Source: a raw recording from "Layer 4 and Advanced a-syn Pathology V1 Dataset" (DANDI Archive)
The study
Alpha-synuclein preformed fibrils, which seed Lewy-like aggregates, were injected into mouse primary visual cortex (V1). Neuronal calcium was then imaged there in vivo, in layer 4 at 3-6 months and in other mice at an advanced stage.

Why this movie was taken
It is one of many recordings, a spontaneous activity run in a live Scnn1a-Cre:GCaMP8s mouse 3 months after injection. The file does not say whether this mouse got fibrils or was a control. Two-photon imaging of GCaMP8s, targeted mainly to layer 4 excitatory neurons; it brightens when they fire and does not label aggregates. Left: fluorescence, fixed contrast. Right: same field, dF/F above each pixel's 30th percentile, 0% (black) to +35% (white); fine speckle is noise and embossed edges are tissue motion. The clip is 150 frames over 59.6 s, about 0.4 s apart, each averaging 4 raw frames (1359-1958 of 3000, 10 Hz), so faster changes are blurred. Frames were rigidly aligned, smoothed and reduced from 512 to 320 px. Bleaching is not corrected; depth and scale are not recorded; the view may be rotated or mirrored.

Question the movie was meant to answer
What spontaneous calcium activity, if any, occurs in this field, where and when?

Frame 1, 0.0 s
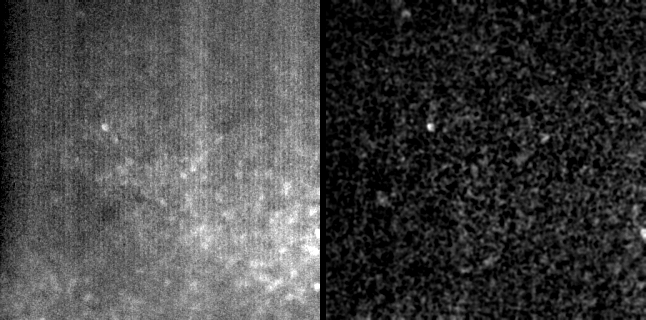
Layer 4 excitatory neurons of primary visual cortex normally receive thalamic input, excite one another locally, and pass visual signals on, mainly to layer 2/3. Without a controlled stimulus they still fire, driven by ongoing thalamocortical and recurrent input and by the animal's arousal state. Spikes open voltage-gated calcium channels, the calcium binds GCaMP8s, and fluorescence rises quickly and then decays as calcium is pumped out, so each brightening reports recent firing, blurred here to about 0.4 s. The recording asks how much of this activity the field supports; in fibril-injected mice, aggregates could alter it through synaptic or excitability changes, but this mouse's treatment is unknown and aggregates are not visible.

At the start the network is mostly quiet. One compact structure, isolated in a dim stretch of tissue, is well above its own baseline, as is another at the field's edge beside the most brightly labelled tissue; a few fainter patches barely clear the noise. These two are probably active neurons or cross-cut processes, since without a scale I cannot tell which. The brightly labelled cluster itself shows little dF/F, so its brightness probably reflects more indicator, better focus or high resting calcium rather than a current burst. Uneven illumination may also contribute.

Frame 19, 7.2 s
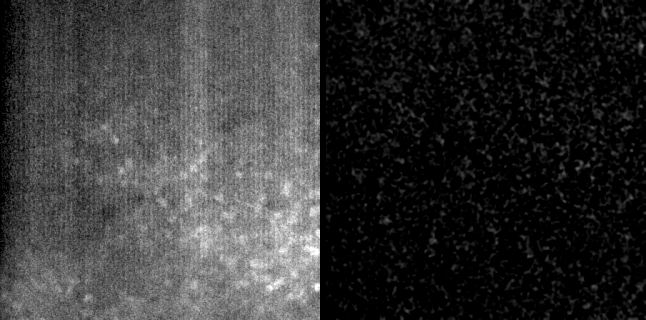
The neurons active at the start stop firing, and their calcium is cleared. The isolated compact structure stays about 24% above its surroundings through 0.4 s, is near 14% at 1.2 s and is lost by 2.4 s, while the structure at the edge beside the brightly labelled tissue fades more unevenly over two to three seconds. In V1, GCaMP8s fluorescence usually halves within about a quarter of a second once a response ends (PMC10060165), so this slower fall probably means that spiking tapered off rather than ending in one short burst.

A weak diffuse rise at 2.8 to 3.2 s and a larger one from 4.8 to 6.0 s, peaking at 5.6 s, then cross the field and are gone by 6.8 s. The haze could be shared input to neuropil, the mesh of dendrites and axons, but a change in illumination or brain position would look similar. Two compact structures, one in the sparse tissue near the first and one at the border of the dense tissue, rise with the second swing and are still about 10% above their surroundings at 6.4 s as the haze falls, so a little spiking there is likely. Activity remains sparse, with no burst recruiting many cells.

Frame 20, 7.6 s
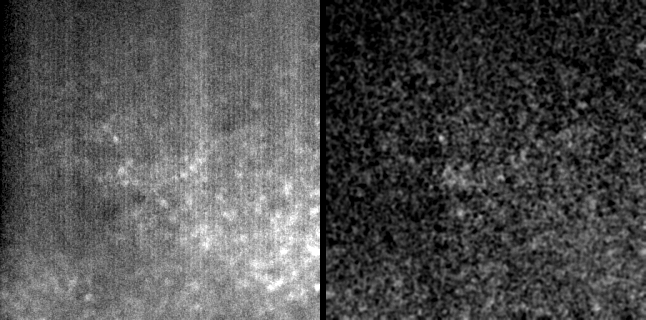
The labelled tissue brightens almost at once, within a single 0.4 s step. The diffuse GCaMP8s signal rises about 9% in the densely labelled region and about half that in the sparsely labelled tissue. A few compact structures rise above it: one small bright spot, a loose group just beyond it toward the dense tissue, and one or two fainter neighbours. The small spot is the structure that was weakly raised from about 5 to 6.4 s, so it is probably a layer 4 neuron or process that spikes repeatedly, while the haze could report shared thalamocortical or recurrent input to neuropil. In other V1 recordings, neuropil activity is coherent over at least 200 micrometres (PMC5519560).

A rise this fast fits GCaMP8s. A return to the imaging plane would sharpen some cells and lose others, but the cells keep their layout and brighten by nearly the same proportion as the tissue around them, so axial movement is not the likely cause. A brief change in excitation or detected light remains possible. Whether the compact spots outlast the haze would help separate firing from a shared change.

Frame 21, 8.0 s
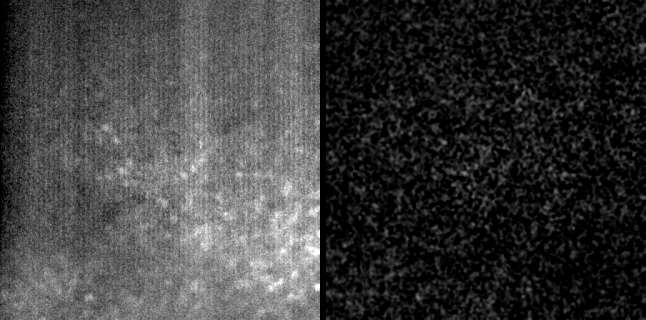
The brightening does not continue as a longer calcium transient. Within one 0.4 s step the diffuse signal falls to near baseline across the field, and the loose group goes with it. GCaMP8s in V1 usually halves within about a quarter of a second after a response ends (PMC10060165), so a brief shared input to neuropil could clear this fast, and the speed alone does not require brain movement.

The small bright spot does not quite follow: it is still about 8% above its surroundings at the same place, mild evidence that this neuron or process was spiking on its own account. The labelled cells keep their layout through the rise and the fall and dim in step with the tissue around them, which gives no sign of a focus shift, although a brief change in illumination would also scale cells and neuropil together. No neuron now shows strong activity, though out-of-focus cells could still be firing unseen.

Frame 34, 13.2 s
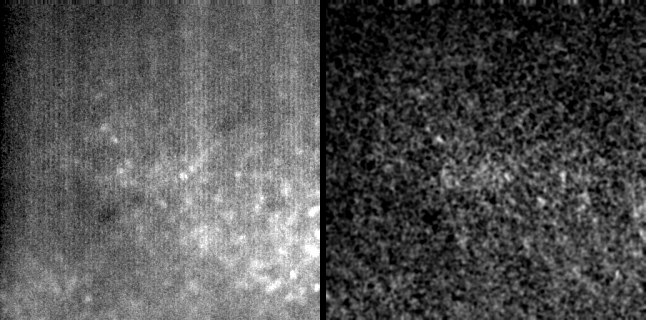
Two neurons, or cross-cut processes, now stay active while the field-wide GCaMP8s signal swings around them. The diffuse signal is lowest at 8.8 s, most completely in the dense region, peaks at 11.6 s, drops at 12.0 to 12.8 s, and is brightest at 13.2 s. A compact structure bordering the dense tissue, the one weakly raised near 6 s, reaches about 16% above its surroundings at 11.6 s, holds that at 12.0 s after the haze has collapsed, dips at 12.4 s, and is back to about 15% at 12.8 s while the haze is still low. The small spot in the sparse tissue from 7.6 s behaves similarly, at about 10 to 16% from 11.2 to 12.8 s. A field-wide input, focus shift or light change should move these with the haze, so repeated spiking is the better reading.

The peak at 13.2 s is less secure. The tissue has shifted slightly sideways and the dense cluster's cells look broader, so brain movement probably contributes, and the several spots standing out then, including others in the sparse tissue, are weak evidence for neurons firing together.

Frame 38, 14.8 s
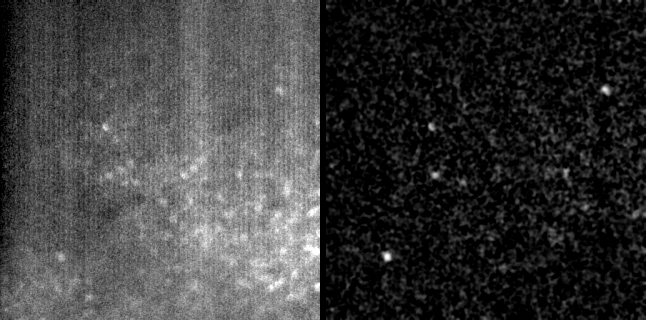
A few widely separated structures now brighten while the diffuse signal around them falls. Two isolated structures in sparsely labelled tissue, at nearly opposite ends of the field, emerge at 14.4 s and by 14.8 s are about 24 to 28% above their surroundings, as the haze drops to near baseline. The isolated structure that was active at the start is raised again at the same place, about 11% at 13.6 s and 17% at 14.8 s. Shared neuropil input cannot explain these, so they are good candidates for layer 4 neurons, or their processes, firing sparsely.

Two close neighbours between them behave differently: one is bright at 14.0 and 14.4 s and weaker by 14.8 s, while the other appears only at 14.4 s and persists. Such staggered timing fits separate short bursts, with calcium cleared in each cell on its own schedule. Yet the tissue pattern is briefly less well matched at 14.4 s, and a cell in the dense cluster near its edge flares at 14.0 s and is gone as these distant spots appear, so a small movement may have exchanged some cells. Gradual decay at fixed positions would favour firing.

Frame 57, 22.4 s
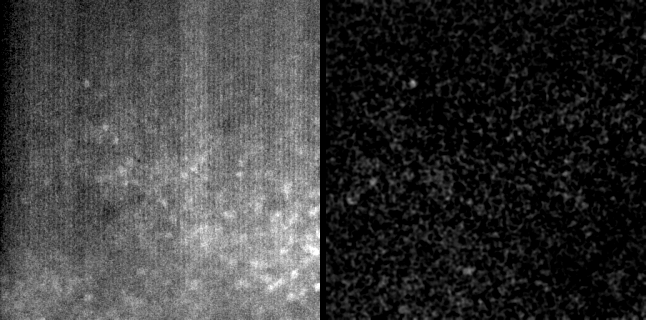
The firing candidates from 14.8 s decline over about a second rather than growing into a larger event. Both isolated structures fall stepwise at fixed places to a weak level by 16.0 s, as expected when spiking ends and calcium is cleared, and both keep faint traces, the far one to about 18 s and its counterpart toward the dense side to about 20 s. The structure active at the start is raised through 16.4 s and again at 18.0 to 18.4 s.

A different cell in the dense cluster from the one that flared at 14.0 s stays about 12 to 18% raised from 14.4 to 20.0 s through several haze changes, peaking near 17.6 s, so it is probably firing repeatedly. The haze rises again around 17.2 to 18.0 s, and a spot at the border of the dense tissue appears with it, fades by 18.4 s and returns at 19.2 to 20.4 s.

At 20.4 s an isolated structure in the sparse tissue far from the dense cluster flashes to about 21%, is still bright at 20.8 s and is gone by 21.2 s, a likely short burst, and a cell in the dense tissue brightens with it. By 22.4 s the dense tissue is at baseline, while another isolated sparse-tissue structure, building since 20.4 s, remains about 19% raised.

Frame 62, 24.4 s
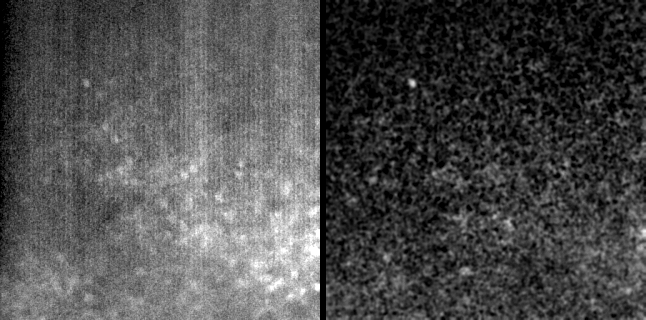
Three widely separated structures, probably layer 4 neurons or their processes, are active together but on their own schedules, the best evidence so far for real firing. The isolated structure in the sparse tissue, raised since 20.4 s, strengthens at 23.2 s to about 25% above its surroundings and stays high through 24.4 s, which suggests repeated spikes. One in the sparse tissue on the near side of the dense cluster is faint at 22.4 and 22.8 s, peaks at about 21% at 23.2 s and declines to half of that by 24.4 s at a fixed place, slower than one short GCaMP8s transient, so its firing probably tapers. The third is the structure at the field's edge beside the dense cluster that was active at 0.0 s: it rises from 22.8 s, peaks at 23.6 s and is already falling at 24.4 s.

The overlapping rise around 23.2 s could reflect shared input, but the starts and peaks differ by up to seconds, which argues against a single focus shift. At 24.4 s the haze rises, mostly in the dense tissue, while the edge structure falls, so the two are not locked together.

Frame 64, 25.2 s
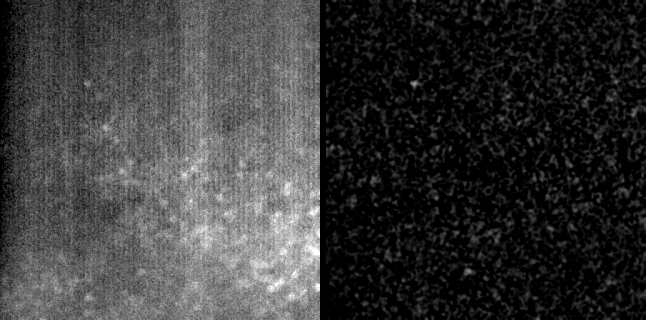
The sustained firing of the last few seconds is ending unevenly. The isolated structure in the sparse tissue dims from about 24% to 17% above its surroundings over 0.8 s while the haze around it falls to baseline; that outlasting tail fits a neuron whose spiking is slowing as calcium is pumped out. The edge structure beside the dense cluster drops within 0.4 s as the haze falls, but it was already declining while the haze was still rising, so its fall need not be a shared change. The structure on the near side of the dense cluster, which peaked at 23.2 s, stays weakly raised throughout, probably from low-rate firing.

As the haze falls at 24.8 s, the compact structure in the far sparse tissue that was active around 14.8 s brightens again at the same place, from a faint start at 24.4 s, and is nearly gone by 25.2 s. Its return in one spot favours a few spikes in one layer 4 neuron over a cell passing through focus by chance. The network is otherwise quiet.

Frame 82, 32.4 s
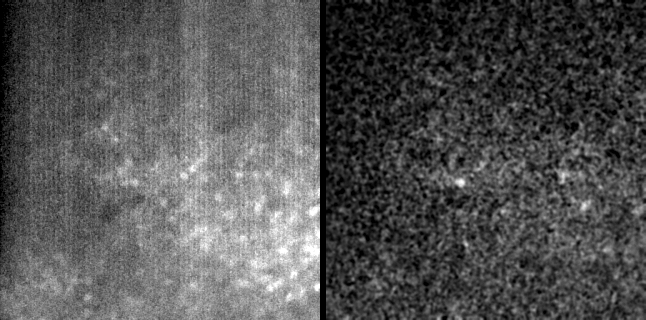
One neuron, or a cross-cut process, within the densely labelled tissue gives one of the longest bouts so far. It is faintly raised at 26.4 and 26.8 s, about 20% above its surroundings by 27.6 s, and still about 16% at 32.4 s at the same place, where it had flashed briefly at 20.4 s. About five seconds is far longer than GCaMP8s takes to clear one short burst, so it is probably spiking repeatedly. The signal persists while the haze rises and falls, and a close neighbour that lit up with it at 27.6 s is gone by 28.4 s, which argues against a shared field-wide cause.

A second slow bout is weaker. The far sparse-tissue structure active at 14.8 and 24.8 s rises again by 26.8 s to about 17% and declines over some four seconds, so that neuron is probably also firing at a falling rate. Meanwhile the isolated structure that was dimming at 25.2 s clears by 26.0 s.

At 32.4 s the haze rises widely without any loss of the cell pattern, and a compact structure beside a small group of labelled cells in the sparse tissue, active earlier at 14.0 to 14.4 s, stands about 20% above it. This is probably a new burst, though one coinciding with a shared change.

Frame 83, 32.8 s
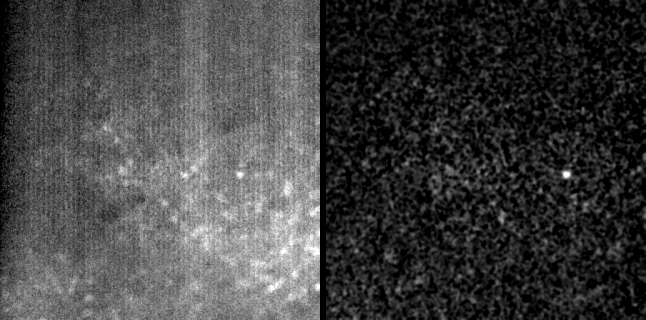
One neuron, or a cross-cut process, at the sparse border of the dense tissue now fires strongly. A weakly raised patch lay at almost the same place at 32.4 s, and this is the structure that stayed active from 11.6 to 12.8 s. Within 0.4 s it becomes a compact spot about 26% above its surroundings, and a clear bright point in the fluorescence itself, while the haze falls sharply and no neighbour follows. Shared neuropil input would not produce this, and the speed suits calcium entry during several closely spaced spikes reported by GCaMP8s. Its repeated return to one place makes a chance passage through focus less likely.

The candidate in the sparse tissue at 32.4 s disappears together with the haze. GCaMP8s can clear a few spikes in this time, and the tissue moves sideways only slightly, so a very brief burst and a movement effect remain equally open. The long-active cell in the dense tissue has dropped to about half its previous level, so its five-second bout is probably ending.

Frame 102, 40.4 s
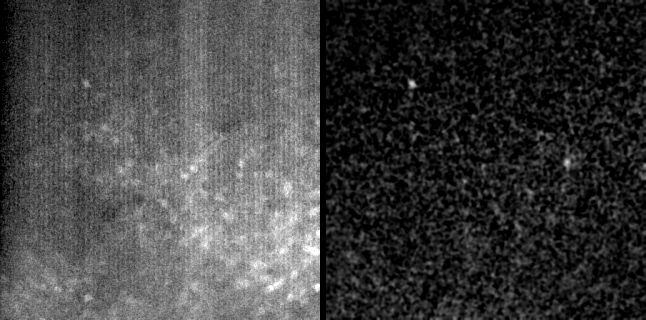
Two neurons, or cross-cut processes, now fire repeatedly on different schedules, while the rest of the network stays sparse. The structure at the border of the dense tissue comes in two waves: it sags to about 15% at 33.6 s, rebounds to about 25% at 34.0 s, holds through 35.2 s, then declines to about 10% at 36.0 s. By 36.8 s an immediate neighbour is raised instead and remains so, at about 10 to 19%, through 40.4 s. Both are visible side by side in fluorescence at 36.8 s, so this is not one cell sliding sideways, though a small axial shift could exchange them.

The isolated structure far off in the sparse tissue is the one that fired from 20.4 to 25.6 s. It rises quickly, from about 15% at 34.0 s to over 30% at 34.8 s, and then fluctuates for more than five seconds, dipping to about 13% at 40.0 s and recovering to about 23% at 40.4 s. This uneven plateau, independent of the haze, fits repeated bursts rather than slow accumulation. A third structure, within a labelled group in the sparse tissue, stands out only at 38.0 s, as the haze rises, and is weaker evidence.

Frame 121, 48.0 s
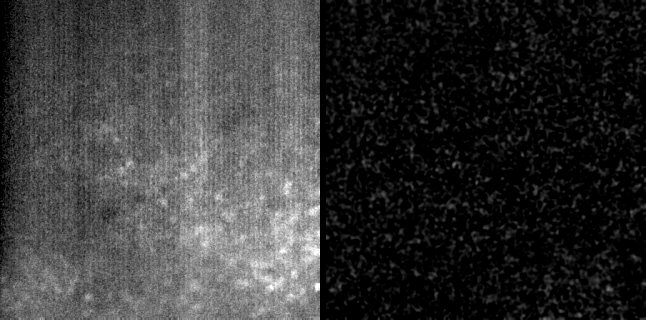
Two layer 4 neurons, or cross-cut processes, keep firing and then fall quiet. The isolated structure in the sparse tissue stays about 24% above its surroundings through 42.0 s, some eight seconds after its rise and the longest bout yet. The second structure at the dense tissue's border peaks again at 41.6 s, at about 21%. Both then drop between 41.6 and 42.4 s while the haze stays moderate, so they probably stopped spiking rather than left focus; the isolated one leaves a weak trace to 43.2 s. Two briefer candidates appear meanwhile, one near the border at 40.4 to 41.6 s and one in the dense cluster at 42.4 to 43.2 s.

At 45.6 s the haze rises across the field with three scattered compact structures, and vertical striping, a detector or alignment effect, is visible. All three outlast the haze into 46.0 s. The one at the far sparse edge lasts longest, still about 15% at 46.8 s and only a trace by 48.0 s, so it probably fires more than once. At 47.6 s the diffuse signal rises almost only in the dense region and is gone by 48.0 s, possibly shared input confined to that neuropil. No neuron then shows strong activity.

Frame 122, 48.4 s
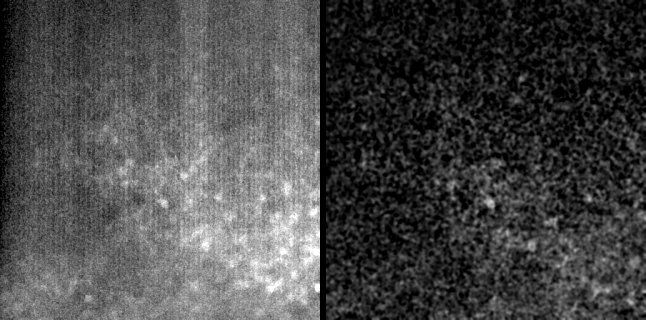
The labelled tissue brightens within one 0.4 s step, by about 8% in the densely labelled region and only 2 to 3% in the sparse tissue. Cells there brighten in nearly the same proportion as the tissue between them and keep their layout, so a return toward the imaging plane is not the likely cause. Shared thalamocortical or recurrent input to the neuropil could raise calcium this fast and would be strongest where labelled processes are densest; a change in excitation or detected light, diluted by background in the sparse tissue, could look much the same.

Above the haze, one compact structure at the sparse border of the dense tissue rises most, about 16% above its surroundings, with weaker ones nearer the cluster. Each of the clearest lies on a labelled structure, so a few layer 4 neurons are probably also spiking. Signal outlasting the next fall in haze would support that.

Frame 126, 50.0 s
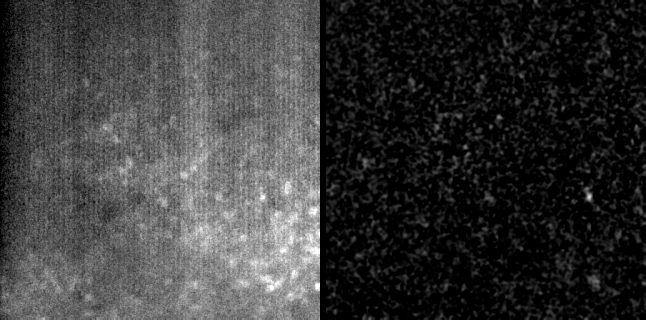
Two layer 4 neurons, or cross-cut processes, probably fire as the field-wide signal collapses. One lies just outside the dense cluster. Slightly raised at 48.4 and 48.8 s, it jumps to about 24% above its surroundings at 49.2 s, peaks near 28% at 49.6 s and is still about 22% at 50.0 s, at the same place and on a cell visible in fluorescence. Its rise against falling haze, with no neighbour following, fits calcium entry during several spikes. The other, isolated at the far sparse side, is the structure that fired at 45.6 s. It is bright from 48.8 s, holds near 20% to 49.6 s as the haze falls, and is at about half that by 50.0 s, a delayed decline that fits calcium clearance when spiking stops.

The haze peaks at 48.8 s, mainly in the dense tissue, and lingers there as a diffuse patch at 49.2 s. A small movement probably adds to it, since the cell pattern matches slightly less well. The compact structure that led at 48.4 s fades steadily and is gone by 49.6 s, consistent with a brief weak burst.

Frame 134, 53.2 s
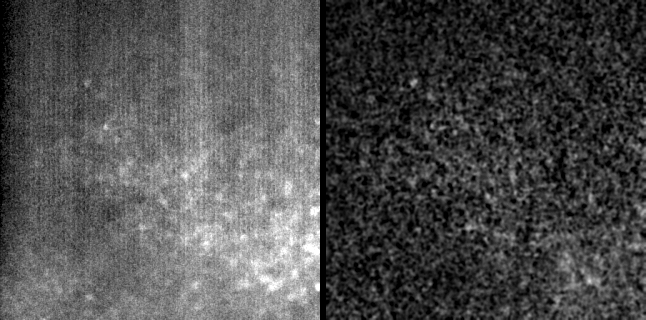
The neuron, or cross-cut process, just outside the dense cluster probably fires a second short burst before going quiet. Its GCaMP8s signal declines through 50.8 s to about 11% above its surroundings at 51.2 s, at a fixed position. This takes longer than GCaMP8s needs to clear one burst, so spiking probably tapered. It then jumps to about 18% at 51.6 s, is weaker at 52.0 to 52.4 s and is lost in the background by 52.8 s. The rebound is less secure than the first decline, because at 51.6 s an irregular diffuse patch also brightens within the dense cluster and collapses by 52.0 s.

By 53.2 s the haze has risen in two steps across most of the field, either shared input to neuropil or a change in detected light. The isolated structure in the sparse tissue that fired from 34.0 to 42.0 s, faint at 51.6 and 52.8 s, now stands about 16% above it, possibly starting another burst. The dense cluster's raised patch looks diffuse, making it weaker evidence for firing. Persistence of the isolated signal after the haze falls would favour spiking.

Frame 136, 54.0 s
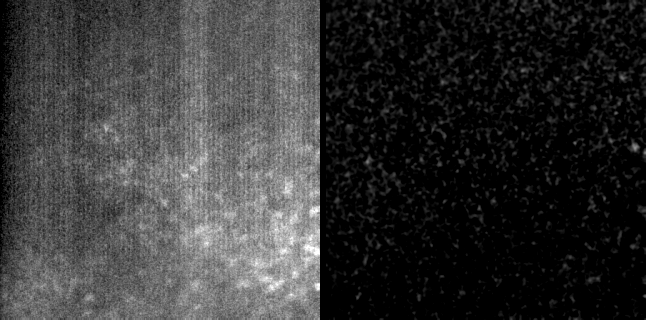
The labelled tissue loses its diffuse GCaMP8s signal in two steps, and the isolated neuron or process in the sparse tissue fades with it. Its signal is about 10% above its surroundings at 53.6 s, while some haze remains, and gone by 54.0 s, along with its point in the fluorescence. A few spikes quickly cleared would look like this, and the site's two long earlier bouts favour a weak third one, but alone this rise does not prove firing.

In the dense cluster, the diffuse patch shrinks at 53.6 s to a compact remnant, perhaps one cell with residual calcium, and little is left at 54.0 s. The dense region drops furthest. Its cells dim in step with the tissue between them and keep their pattern, so there is no clear sign of an axial shift; a fall in shared neuropil calcium, or in detected light, fits better.

One compact structure near the field's edge, beyond the dense cluster, stands out alone at 54.0 s, about 15% above its surroundings. It was also weakly raised at 51.6, 52.4 and 53.6 s, so this is probably a neuron firing intermittently.

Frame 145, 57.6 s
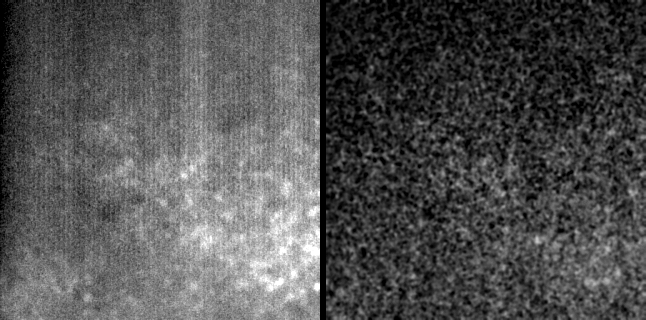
The neuron, or cross-cut process, near the field's edge beyond the dense cluster probably fires another brief, weak burst. Its GCaMP8s signal drops to the noise by 54.4 s, returns at the same place at 56.0 s, about 18% above its surroundings, and is roughly half that at 56.4 s. It stands out in low haze and in raised haze alike, which favours spiking over displaced tissue. A second compact structure nearer the cluster appears at 56.0 s, at almost the position of the neuron that fired at 49.2 to 51.6 s, so that neuron may have spiked again, though a slight tissue shift makes the match uncertain.

The diffuse signal rises briefly at 55.6 s, falls below baseline by 56.8 s, most completely in the dense tissue, then rises across the field by 57.6 s in the largest single step so far, strongest there. The cells keep their pattern and brighten with the tissue around them, so shared neuropil input or a change in light fits better than axial motion. One compact structure at the cluster's border rises above this haze; only persistence after the haze falls would make it a convincing burst.

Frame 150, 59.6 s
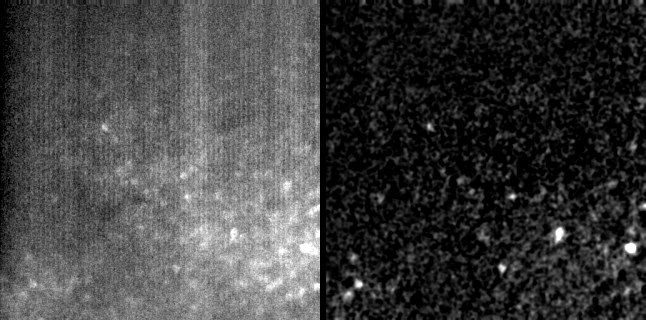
Several layer 4 neurons, or cross-cut processes, now fire in staggered bursts, giving the clearest sequence of the clip. One beside a labelled group in the sparse tissue, active before at 14.0 and 32.4 s, jumps to about 40% above its surroundings at 58.4 s and declines through 28% and 17% to 11% at 59.6 s. Another, on the near side of the dense cluster, jumps to about 36% at 58.8 s and declines to 24% by 59.6 s. Abrupt rises followed by fixed-position decays on separate schedules fit spike-driven calcium entry and clearance better than one shared focus shift. The isolated structure active at 0.0 s is raised again from 58.4 s.

Recruitment then widens. At 59.2 s a sparse-tissue structure and one in the dense tissue brighten, and at 59.6 s two in the dense tissue flare, one with a bright rim and darker centre like a cell body, as the haze falls. The tissue also moves: the frame at 58.8 s is blurred, and by 59.6 s the dense side has shifted more than the rest. The animal may have moved, possibly with a change in arousal, but motion could also expose cells, and the clip ends before the last flares can be tested. The border candidate from 57.6 s did not persist.

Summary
Layer 4 excitatory neurons of V1 combine thalamic and local recurrent input. When they spike, calcium enters, GCaMP8s brightens, and the signal decays as calcium is pumped out. Over this minute the network stays mostly quiet, with scattered, staggered activity in a limited set of neurons or cross-cut processes, at least seven of which are active in two or more separate bouts at the same place. Two structures active at 0.0 s fade within about two to three seconds and return later, one near 14.8 and 58.4 s, the other near 23.6 s. Widely separated ones brighten at 14.4-14.8 s, and three overlap around 23.2 s on different schedules. Longer signals include one in the dense tissue from about 27.2 to 32.4 s, one at its border from 32.8 to 35.6 s, and an isolated one from 20.4 to 25.6 s and again from 34.0 to 42.0 s, probably through repeated spiking. Shorter bouts recur at 45.6-50.0 s, 49.2-51.6 s and 58.4-59.6 s. A diffuse signal repeatedly rises and falls across the field, as at 7.6, 13.2, 32.4, 48.4 and 57.6 s, by about 8-10% in the dense tissue and less in the sparse tissue. Cells mostly scale with it and keep their pattern, so loss of focus is not its main cause; shared neuropil input or a change in excitation or detected light are the leading explanations. Movement is clearer at 13.2-14.4 s and 58.8-59.6 s.

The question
The movie answers partly. Spontaneous activity is present, and the convincing part is sparse, local and mostly asynchronous, in both the sparse tissue and the dense tissue and its border. The best evidence is signal that keeps its place and follows its own schedule despite haze changes: 11.6-12.8 s, 14.4-16.0 s, 20.4-25.6 s, 27.2-32.4 s, 32.8-42.0 s, 48.8-51.6 s and 58.4-59.6 s. The field-wide swings cannot be assigned to synchronous firing, and the wider flare at 59.2-59.6 s coincides with tissue movement and cannot be tested because the clip ends. Cells out of focus, or active for most of the clip, could be missed. Without scale, spike calibration or known treatment, the movie cannot give firing rates or any effect of alpha-synuclein.

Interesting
1. The same few sites keep returning. The isolated structure active at 0.0 s is raised again at 14.8 and 58.4-59.6 s, and others repeat two to four times. They may be unusually excitable neurons, or bright cells re-entering focus. Confidence in recurrence is high, in firing moderate to high, since the bouts do not follow the haze. Test it with volumetric imaging, a calcium-independent red marker and targeted recording.

2. Signals last from under a second to about eight. GCaMP8s in V1 usually halves within a quarter of a second after a response (PMC10060165), so the long ones probably reflect continued spiking, although calcium buffering and extrusion could also differ between cells. Confidence is high that durations differ, moderate on cause. Simultaneous electrophysiology, or decay after a fixed number of evoked spikes, would separate these.

3. Most cells in the densely labelled cluster are persistently bright but show little independent dF/F. They could have high indicator expression, raised resting calcium or low firing; a bright baseline also lowers dF/F. Confidence in the pattern is moderate, in any physiological meaning low. Lifetime calcium imaging, expression measurement and visual stimulation would help, followed by histology for aggregates.

